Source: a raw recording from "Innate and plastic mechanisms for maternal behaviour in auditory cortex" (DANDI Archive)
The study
The authors image calcium in excitatory or inhibitory neurons of the auditory cortex of female mice while playing tones, pup distress calls and tempo-morphed calls. They ask how much cortical sensitivity to pup calls is innate and how pup experience and oxytocin shape it.

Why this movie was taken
It belongs to a series following virgin females (C57BL/6) co-housed with a mother and litter, tested for retrieval every 12 h and imaged from the naive baseline onwards; this female had just begun to retrieve pups. In vivo two-photon imaging of a calcium indicator (type not recorded) in inhibitory neurons; a cell brightens as calcium rises with firing. Prototypical calls (most common interval between syllables) and non-prototypical calls were played, but sound times are not stored, so changes cannot be tied to particular sounds. One grey panel, 230 frames over 58.62 s (about 0.26 s apart), from raw frames 57-290 of 1220. Centred 5-frame running mean (1.3 s) and slight spatial smoothing blur fast events; fixed contrast; no motion or bleaching correction. Fine flickering grain is photon noise. Scale not recorded; the picture may be rotated or mirrored.

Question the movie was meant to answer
Do inhibitory neurons change brightness during the period of pup-call playback, and if so which cells, when and how strongly?

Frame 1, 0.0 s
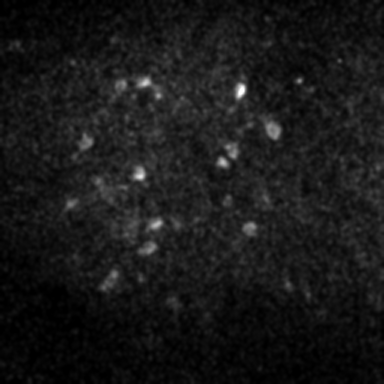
Inhibitory interneurons of the auditory cortex are carrying the calcium indicator here, scattered singly or in small groups among unlabelled, mostly excitatory cells that do not show against the dim background. When an interneuron fires, voltage-gated channels admit calcium and its soma brightens, then fades over roughly a second or more as calcium is pumped out. These cells release GABA onto pyramidal neurons and one another, setting how strongly and how selectively cortex answers sound. In other work on virgins co-housed with a mother and litter, auditory-cortex responses to pup calls grow up to the onset of retrieval, and oxytocin promotes plasticity there [PMC8387235]. In this female, which has just begun retrieving, the recording asks which interneurons change activity during call playback.

About fifteen to twenty somata stand out now, at very unequal levels. One compact, elongated cell is by far the brightest, while a larger neighbour shows a ring with a dimmer centre, as expected if the indicator is kept out of the nucleus. Two cells sit almost touching, and several others are barely above the neuropil. A single frame cannot separate firing from indicator expression or focal depth, so the brightest cell may be active or simply well filled; only change over time will tell.

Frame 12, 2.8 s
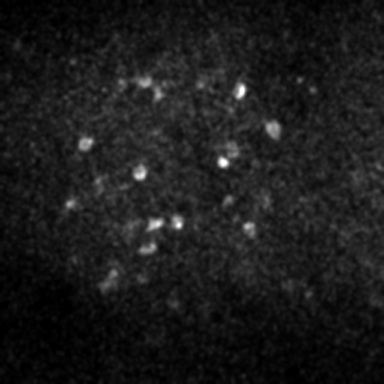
A few interneurons have raised their calcium while most have not, so this looks like firing in selected cells rather than a network-wide surge. The clearest is the rightmost soma of a lower row: barely above neuropil at first, it emerges at about 1.5 s and levels off at several times its starting signal by 2.6-2.8 s, now rivalling the brightest cells. Its elongated neighbour, the middle cell of that row, brightens by only about half over the same second and has begun to ease. Such a climb probably reflects repeated spikes adding calcium faster than pumps clear it, though the running mean stretches the onset.

In the touching pair, the smaller cell brightens from about 1 s and then holds, while its partner dims somewhat. Mutual inhibition could do this, but one pairing is no proof. The cell at the far left also brightens into a clearer ring, and one in the upper left group fades; these changes of outline could partly be a small focal shift. The initially brightest cell stays nearly steady, which could mean strong filling or sustained firing, although its clipped centre would hide a further rise.

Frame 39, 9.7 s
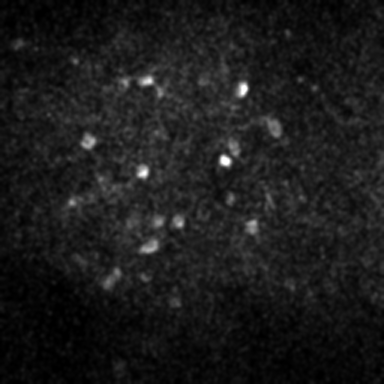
Interneurons here are modulating their activity on separate schedules, with no shared surge. The rightmost lower-row soma that peaked at about 2.7 s loses its signal over about two seconds, as expected if firing eased and pumps cleared its calcium; it stays faint until about 8.5 s, then partly recovers by 9.7 s. The far-left ring cell follows a similar course, nearly fading out at 6.1 s before returning, so the two may share an input. The central soma, the bright left one, does the reverse, brightest from about 5 to 8.7 s and weaker by 9.7 s.

In the touching pair, the smaller cell dips near 6 s and recovers, but its partner is also clear at 9.7 s, which weakens the mutual-inhibition idea. The elongated middle cell of the lower row ends dimmer and rounder, and a process appears beside the large ring cell; with a slight drift, this suggests some focal change. Opposite changes could partly reflect cells at different depths, although the elongated upper cell stays bright throughout.

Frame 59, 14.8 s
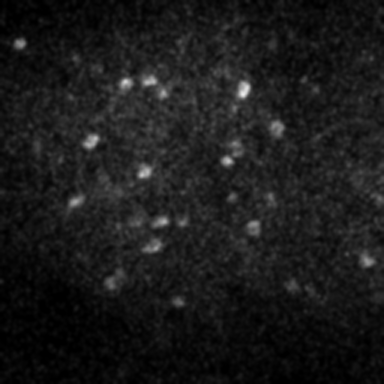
The focal plane has probably slid to a different slice, because several interneurons that share no other schedule dim together between about 10.5 and 13 s. The elongated upper soma, until now the steadiest, loses roughly a third of its signal above background, the central soma about two fifths, and the smaller cell of the touching pair half, while the tissue moves sideways and both the large ring cell's process and the strand near the left soma drop out. Separate firing changes would be unlikely to coincide with lost dendrites. The pair's smaller cell stays low to 14.6 s, so a fall in firing may add to its loss, but its partner remains a faint ring and does not rise in return, further weakening the mutual-inhibition idea.

Other cells come into view over the same seconds, as a new slice would produce. A soma near the right edge, undetectable at 9.7 s, emerges at 11.5-12.3 s and persists; the leftmost cell of the upper left group and one in the far upper left corner strengthen late, and the far-left cell brightens. In the row of three lower cells, the rightmost fades by 11.5 s while its middle neighbour brightens only until about 12.5 s. Any of these could include new firing, but none can be separated from depth.

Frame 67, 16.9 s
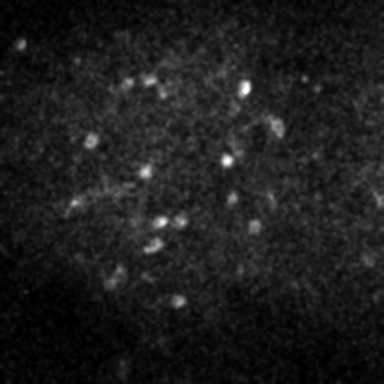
Much of the change here probably comes from tissue moving back through the focal plane rather than from interneurons changing their firing. The large ring cell regains its process by 16.6-16.9 s, a long, dendrite-like strand emerges beside the elongated soma at the left from about 15.9 s, and the upper bright soma recovers most of its earlier loss. Calcium entry alone is unlikely to redraw so many outlines together. Cells that appeared with the previous slice also fade: the right-edge soma, the leftmost upper-group cell and the far upper left soma dim, while the rightmost cell of the lower row returns.

The smaller cell of the touching pair brightens steadily from about 15 s to near saturation while its partner fades. Renewed firing is possible, but its earlier dimming coincided with the opposite shift, so depth may explain both, and neither supports mutual inhibition. The middle lower-row cell and a soma at the bottom of the field also brighten, the latter roughly doubling by 16.6 s, with the same ambiguity.

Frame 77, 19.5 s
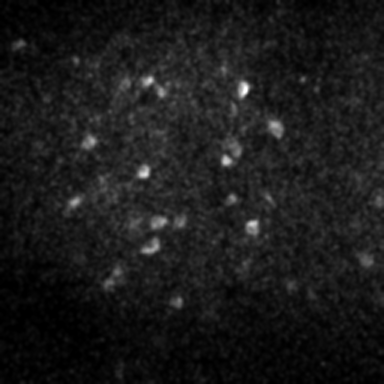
The focal plane appears to swing back through the tissue, so most interneurons change brightness because a different slice of each is sampled, not clearly because they fire. The large ring cell loses its process and becomes a compact soma by 18.7 s, while the dendrite-like strand beside the elongated left soma fades from about 18.2 s. In the touching pair, the larger cell regains its ring from 17.4 s onward as the smaller one dims only modestly. This repeats their earlier inverse pattern and favours depth over inhibition.

Two cells are better candidates for firing, though neither is secure. The small soma below the pair brightens at about 17.7–18.2 s and falls by 19.5 s, a time course that a short burst followed by calcium clearance would give. The soma to its lower right climbs from 18.7 s, but also sharpens into a ring. The middle and right lower-row cells fade together from 18.2 s, again probably through depth. No network-wide surge appears.

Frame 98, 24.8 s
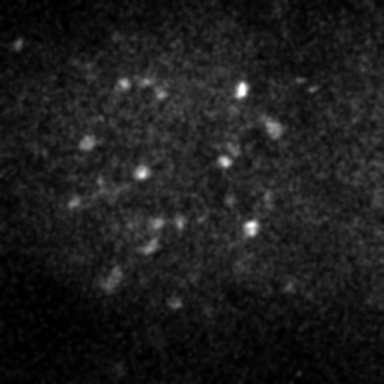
The middle cell of the lower row now gives one of the clearer firing candidates so far. It brightens to near saturation by 20.5-21.2 s, then loses calcium over about three to four seconds and is faint by 24.8 s, as expected if a short burst admitted calcium faster than pumps could clear it. Its right neighbour dims slightly around 21-22 s rather than rising with it, and most other somata hold steady, so this looks more local than a whole-plane shift. The brightening around 16.6 s may therefore have included firing too.

The soma to the lower right of the touching pair climbs in steps, up by about 20 s, fairly level to about 23.5 s, then brighter and more filled by 24.8 s. That could be accumulating calcium, since the climb began before 19 s and spans several changes of slice, but its changed outline, the large ring cell's returning process and the strengthening leftmost upper-group cell point to another depth shift late on. The small soma below the pair fades and partly returns, with no clear new burst. Without sound times, neither rise can be called a pup-call response.

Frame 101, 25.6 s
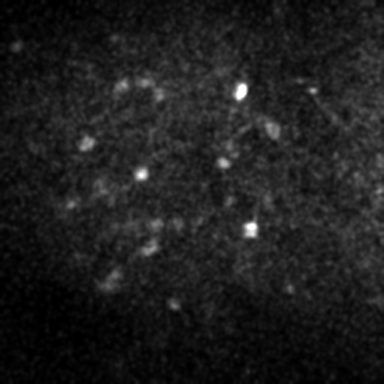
The tissue is probably shifting through the focal plane again, so the imaging slice now crosses interneuron dendrites that lay out of focus at 24.8 s. Within 0.8 s, three cells show processes almost together. A thin one rises from the bright soma to the lower right of the touching pair, faintly from 25.1 s. Another runs from the small compact profile near the upper right from 25.3 s, and by 25.6 s a strand extends from the large ring cell toward the pair. Dendrites cannot grow this fast, and calcium entry is unlikely to reveal them on three cells while the large ring cell's own soma dims by about a quarter; the field also jolts sideways at the same moment.

The pair's larger member loses its ring, and the far upper left soma and leftmost upper-group cell dim, as a new slice would produce. The lower-right soma instead keeps climbing, continuing a rise that began several seconds before this shift, so calcium may be accumulating in it as well as the slice crossing it better. No interneuron gives a secure new firing event.

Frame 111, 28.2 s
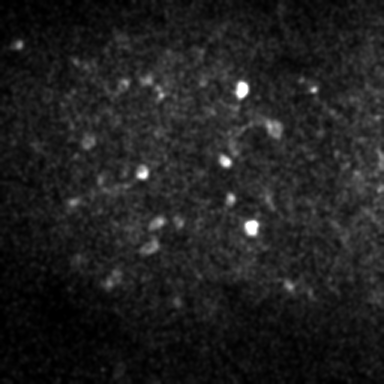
The focal plane keeps moving through the tissue, exchanging one set of interneuron dendrites for another. The lower-right soma loses its thin process by about 26.4-26.9 s, and the dendrite of the small upper-right profile, clearest at 26.1-26.4 s, is nearly gone by 28.2 s. Meanwhile, the large ring cell's process arcs further toward the touching pair, and the strand beside the elongated left soma returns from 26.9 s. The far-left cell fades to a dim ring while the far upper left soma strengthens, again consistent with a new slice.

The lower-right soma stays saturated although its process has left the plane, so sustained firing remains possible, but strong filling would look the same and the clipped signal hides any further rise. The small soma below the pair brightens from about 26.9 s, and the pair's smaller member late, by 28.2 s. Both could be firing more, but their rises accompany the shift, so neither is a secure response.

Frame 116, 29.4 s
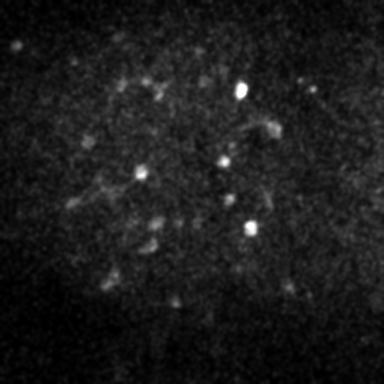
The imaging slice is probably still moving gradually through the tissue, so interneurons and their dendrites are exchanged piecemeal, with no clear new firing. The large ring cell keeps the base of its process but loses the far end near the touching pair. Meanwhile, the strand beside the elongated left soma becomes more continuous and appears forked from about 28.9 s. It runs toward the bright soma to its upper right, so it could belong to either cell. In the lower row, the rightmost of the three cells weakens as a fainter profile beyond it reappears.

The small soma below the pair and the pair's smaller member both peak at about 28.7 s and then dim, reversing their recent rises. Calcium clearance after brief firing would fit, but the far upper left soma and the right-edge neuropil fade too, so a shared depth change is at least as likely. The lower-right soma shrinks slightly yet stays near saturation, leaving sustained firing and strong filling unresolved.

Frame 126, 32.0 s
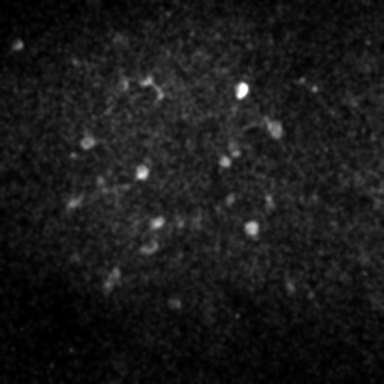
The imaging slice is probably still creeping through the tissue, and it now shows how some of these interneurons are built. The strand at the left sharpens by 31.2-31.5 s into a nearly continuous thin process reaching the bright soma, so it is more likely that cell's dendrite, though overlap in projection is possible. In the upper left group, the middle and right profiles join in a curved strand from about 30.7 s, suggesting that some of what I called separate cells are parts of one neuron. The far-left cell regains its ring while the large ring cell's process thins, again pointing to depth.

The lower-right soma falls steadily from about 29.5 s, losing more than a third of its signal above background by 32.0 s, as the pair's smaller cell and the small soma below it also dim. Reduced firing and calcium clearance could contribute, but a shift in depth could dim all three. The middle lower-row soma becomes brighter and more compact, with the same ambiguity.

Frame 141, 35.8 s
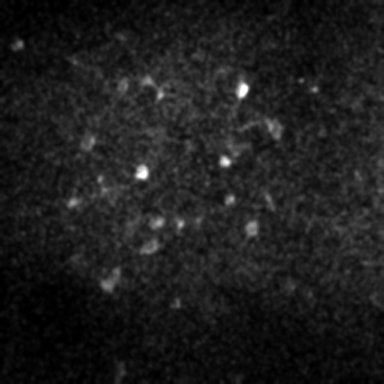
The interneurons again give mixed evidence: the slice seems to move away and return over about three seconds, while a few cells may also be raising their calcium. The large ring cell's process is lost by about 33.8 s and traceable again from 34.6 s. The smaller cell of the touching pair follows the same course, dimming at 32.8-33.8 s, then nearly doubling by 35.3-35.8 s. This shared timing favours depth, although a late burst could add to its rise. Its partner shows a faint ring at 34.6 s that then breaks up, as a new slice would produce.

The rightmost lower-row cell, barely visible until 34.6 s, returns as a compact spot by 35.3 s, with the same ambiguity. The bright left soma also strengthens by roughly a quarter over the interval, while the upper one eases slightly. The lower-right soma instead dims steadily into a faint ring. Calcium clearance fits, as does a slice crossing its nucleus, but either way its brightness was not simply fixed by strong filling. There is no network-wide surge.

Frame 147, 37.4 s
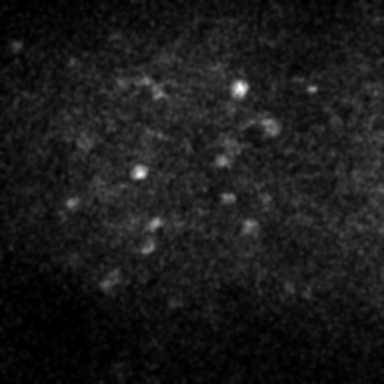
The tissue probably moves again, this time sideways as well as in depth, so by 37.4 s most interneurons lose brightness without clear evidence that they stopped firing together. By 37.1-37.4 s even the two brightest somata soften and dim, the upper one going from elongated to rounder, while the far-left ring and the upper left group's curved strand blur. Nearly all profiles also shift the same way, and averaging across that displacement would spread each cell's signal.

Before this, the small soma below the touching pair brightens by more than half, peaking near 36.5 s, and the upper-right profile rises with it. A short burst would fit, but both also brightened together near 28 s, so they may simply share a favourable slice. Two other cells fade from about 36.1 s: the smaller member of the pair, and the rightmost lower-row cell, nearly gone by 36.9 s. Calcium clearance would fit, particularly since the large ring cell's process stays traceable while the pair's cell dims; this weakens my argument at 35.8 s that their shared timing favoured depth. However, the dendrite beside the left soma fades over the same period, so a new slice remains at least as likely. No interneuron shows a secure calcium rise.

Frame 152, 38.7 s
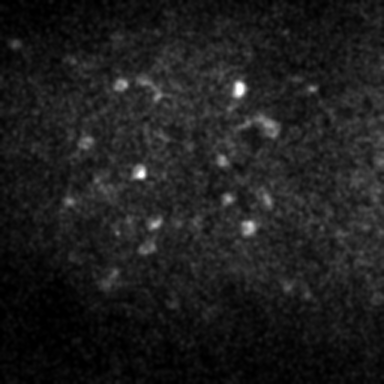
The interneurons come back into sharper view as the tissue probably settles, so most of the dimming at 37.4 s was movement rather than a shared fall in firing. The upper bright soma recovers its elongated outline and saturates by 38.1 s. A faint process appears beneath it, the large ring cell's process sharpens, and the curved strand in the upper left group becomes continuous again. The far-left ring also returns, while the touching pair's larger cell fades as its smaller partner holds nearly steady, so the slice has probably not returned to exactly the same depth.

Two somata gain more than sharpness. The leftmost upper-group cell, a faint smudge until about 38.1 s, becomes a clear ring by 38.7 s, and the lower-right soma brightens from 37.9 s. An elongated profile also begins to emerge above the lower-right soma from about 38.5 s. New calcium entry could drive all three, and their shared onset just after the jolt could mean a common input or a change in arousal, but the slice is still settling. None is yet a secure response.

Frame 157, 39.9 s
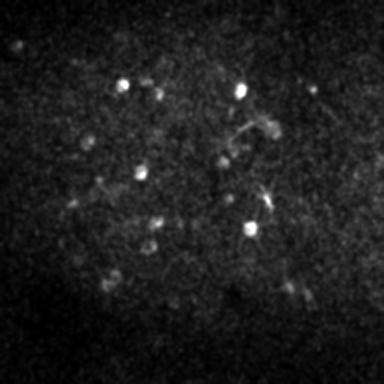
Separate interneuron structures now brighten together within about a second, the best evidence of coincident firing so far. The leftmost upper-group cell fills in from a ring to near saturation by 39.4-39.9 s, the lower-right soma saturates by 39.4-39.9 s, and the elongated profile I noted at 38.7 s brightens several-fold by about 39.6 s and resolves into a thick dendrite splitting into fine branches. That dendrite's axis passes well beside the lower-right soma, so it may belong to another cell whose soma lies out of plane.

The slice has probably returned near a depth crossed at about 25-32 s: the large ring cell's process again arcs to the touching pair and the upper-right profile regains its thin process from about 38.9 s. At 26-30 s, however, the thick dendrite was barely visible and the leftmost upper-group cell dim, so focus alone explains their present brightness poorly; calcium entry fits better. The lower-right soma was already bright at that depth, so its rise is less clear. A slightly different slice cannot be excluded, since the large ring cell's process is also stronger than before and the curved strand in the upper group breaks into two spots. The coincidence, just after a jolt of the tissue, could reflect movement-related drive or a sound; neither was recorded here. The small soma below the pair dims, so this is not a network-wide surge.

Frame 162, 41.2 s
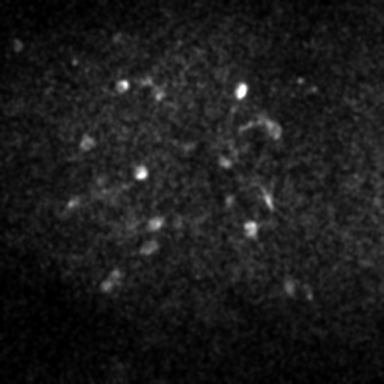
The cells that rose together by 39.9 s are now falling together, as expected if a short bout of firing ended and calcium was being cleared. The leftmost upper-group cell loses about a third of its signal above background by 41.2 s, the lower-right soma drops below saturation and loses about half of its recent gain, and the thick dendrite loses nearly half of its gain by 40.4 s but then holds or edges back up to 41.2 s. The dendrite therefore does not clear steadily ahead of the soma, so their decay gives no sign that they are one cell.

The slice also leaves the depth reached at 39.9 s, which could add to these losses. The large ring cell's process loses its far end near the touching pair by about 40.7 s, the upper-right profile fades with its thin process, and the strand beside the left bright soma faintly reappears. The ring-shaped cell in the lower left also fills in, as a slice missing its nucleus would produce. The upper bright soma stays saturated, and no cell gives a secure new calcium rise.

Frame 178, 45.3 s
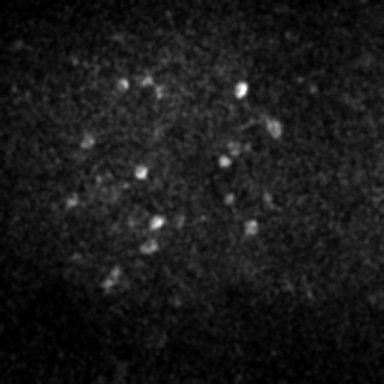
One interneuron gives a renewed firing candidate while the focal plane is probably still drifting. The soma below and to the right of the bright left soma, the middle lower-row cell I flagged at 20.5-21.2 s, brightens from about 42.5 s, peaks near saturation at 43.3 s, then eases, but stays raised and more compact at 45.3 s. The cell just below it changes much less, as a calcium rise in one cell would predict. However, both members of the touching pair strengthen at the same time, the larger reappearing from 43.3 s, so a new slice could contribute.

The lower-right soma dims and becomes a ring by 43.3-44.0 s while the thick dendrite above it fades to a remnant. Calcium clearance would suit both, and would also let the unlabelled nucleus show once the clipped signal no longer hid the centre, so the ring does not by itself favour depth. The leftmost upper-group cell brightens slightly again around 42.5-43.3 s before resuming its decline. The large ring cell's process also thins, and two profiles near the lower right edge fade, so the slice is changing too. The upper bright soma stays near saturation, with no network-wide surge.

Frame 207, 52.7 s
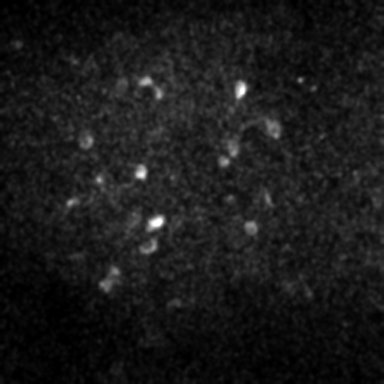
One interneuron now gives one of the stronger firing candidates so far: the middle lower-row soma I flagged at 45.3 s, below and to the right of the bright left soma. It stays bright until about 49.4 s, fades by 50.2 s, remains low at 51.5 s, then climbs to saturation by 52.7 s. Calcium clearance during a lull, followed by renewed spiking, would explain this. The bright left soma, the upper bright soma and the ring cell just below change far less during that last rise, so a whole-plane shift explains it poorly, though a small local depth change remains possible. The earlier fade is less clear, because the pair's smaller cell dims in the same second.

The slice still drifts more slowly around it. The large ring cell's process is nearly lost at 46.6 s and arcs toward the touching pair again by 49.1 s, while the leftmost upper-group cell fades to a dim ring. The pair's smaller cell only weakly recovers, whereas its larger partner has become a clear ring. There is no network-wide surge, and the rise cannot be tied to a call.

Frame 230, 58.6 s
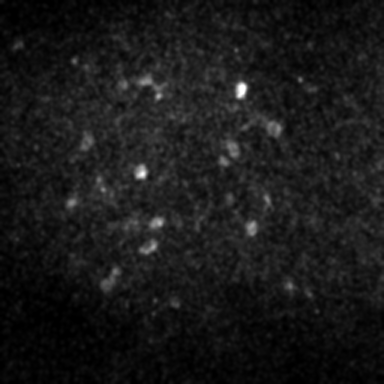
The interneuron below and to the right of the bright left soma is probably clearing calcium after the firing inferred at 52.7 s. It falls from saturation, mostly by about 55.8 s, rises slightly again near 57 s, and ends close to its 50 s level at 58.6 s, while the bright left soma stays nearly steady and the upper one changes only modestly. With the earlier rise, this makes a complete rise and decay in one cell, one of the movie's best firing candidates. The decay takes several seconds with a small rebound, so spiking may have tapered off rather than stopped at once, and the cell also shrinks in outline, so a local depth change could contribute.

Elsewhere the slice still drifts. The large ring cell's process is mostly lost by 55.8 s and partly back at 58.6 s, the touching pair's larger cell keeps a clear ring, and the left dendrite fades by 57.6 s. The leftmost upper-group cell and the pair's smaller cell brighten briefly together near 56 s, and a profile near the lower right edge brightens late, all with the same ambiguity. Through this minute, inhibitory activity shows scattered single-cell changes and one coincident rise in a few structures at 38.5-39.9 s, with no network-wide surge and none attributable to a call.

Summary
Auditory cortical interneurons release GABA onto pyramidal cells and one another, shaping how strongly cortex answers sound. Firing admits calcium, the indicator brightens, and pumps then clear it. Here perhaps fifteen to twenty somata stay recognisable for the minute, with no network-wide surge. Tissue motion accounts for much of the change: several bright somata dim together at 11-13 s, the field jolts sideways near 25 and 37.5 s, and the large ring cell's dendrite comes and goes (clear around 16.6, 26-29, 39.9 and 49.1 s).

A few cells also show rises and falls suggestive of firing. The middle lower-row cell, below and right of the bright left soma, does so repeatedly: it peaks at 20.5-21.2 s and is faint by 24.8 s, peaks again near 43.3 s, fades by 50.2 s, peaks at 52.7 s and decays by 58.6 s. The lower-right soma climbs from about 17 s to saturation at 26-29 s, dims by 35.8 s, and saturates again at 39.9 s together with the leftmost upper-group cell and a thick branched dendrite; all three then decay over several seconds. The upper bright soma stays bright almost throughout, but is clipped.

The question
The movie answers partly. Some interneurons change brightness markedly, but few changes are secure as firing, and none can be linked to a call because sound times are missing. One strong candidate is the middle lower-row cell, which rises from low at 51.5 s to saturation at 52.7 s and decays by 58.6 s while nearby cells change less, and had a similar episode at 20-25 s. The other is the coincident rise at 38.5-39.9 s: the leftmost upper-group cell and the thick dendrite brighten several-fold, yet were dim at 26-30 s when the slice looked similar. The lower-right soma rises with them, but depth could explain more of its change. Saturation hides peak size, so strength cannot be measured. Weak or brief responses could have been missed.

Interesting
1. The lower-right soma, the leftmost upper-group cell and the branched dendrite brighten together just after the 37.5 s jolt. Movement and arousal change interneuron activity in auditory cortex in other work [PMC10216262, PMC6751373], so a movement-related drive, a sound, or a residual depth change could lie behind it. The coincidence is clear; the cause is a guess. Sound times, locomotion and pupil records with a calcium-independent marker would separate these.

2. The branched dendrite brightens with the lower-right soma, but its axis passes well to one side and its decay does not lead the soma's. It may belong to a neighbouring interneuron whose soma is out of plane, so the pair could be two cells sharing an input. Confidence is low, since dendrites bend. Volumetric imaging would trace it.

3. The upper and left bright somata look filled, unlike ring-shaped neighbours. They could be tonically active interneurons, or strongly expressing cells with indicator in the nucleus, which in other work accompanies altered calcium dynamics [PMC9699699]. Clipping alone can also hide a dimmer nucleus, and neither cell is truly constant: both dim at 11-13 s. I cannot choose between these. Unclipped raw data, a nuclear marker and subtype staining in the same cells would help.

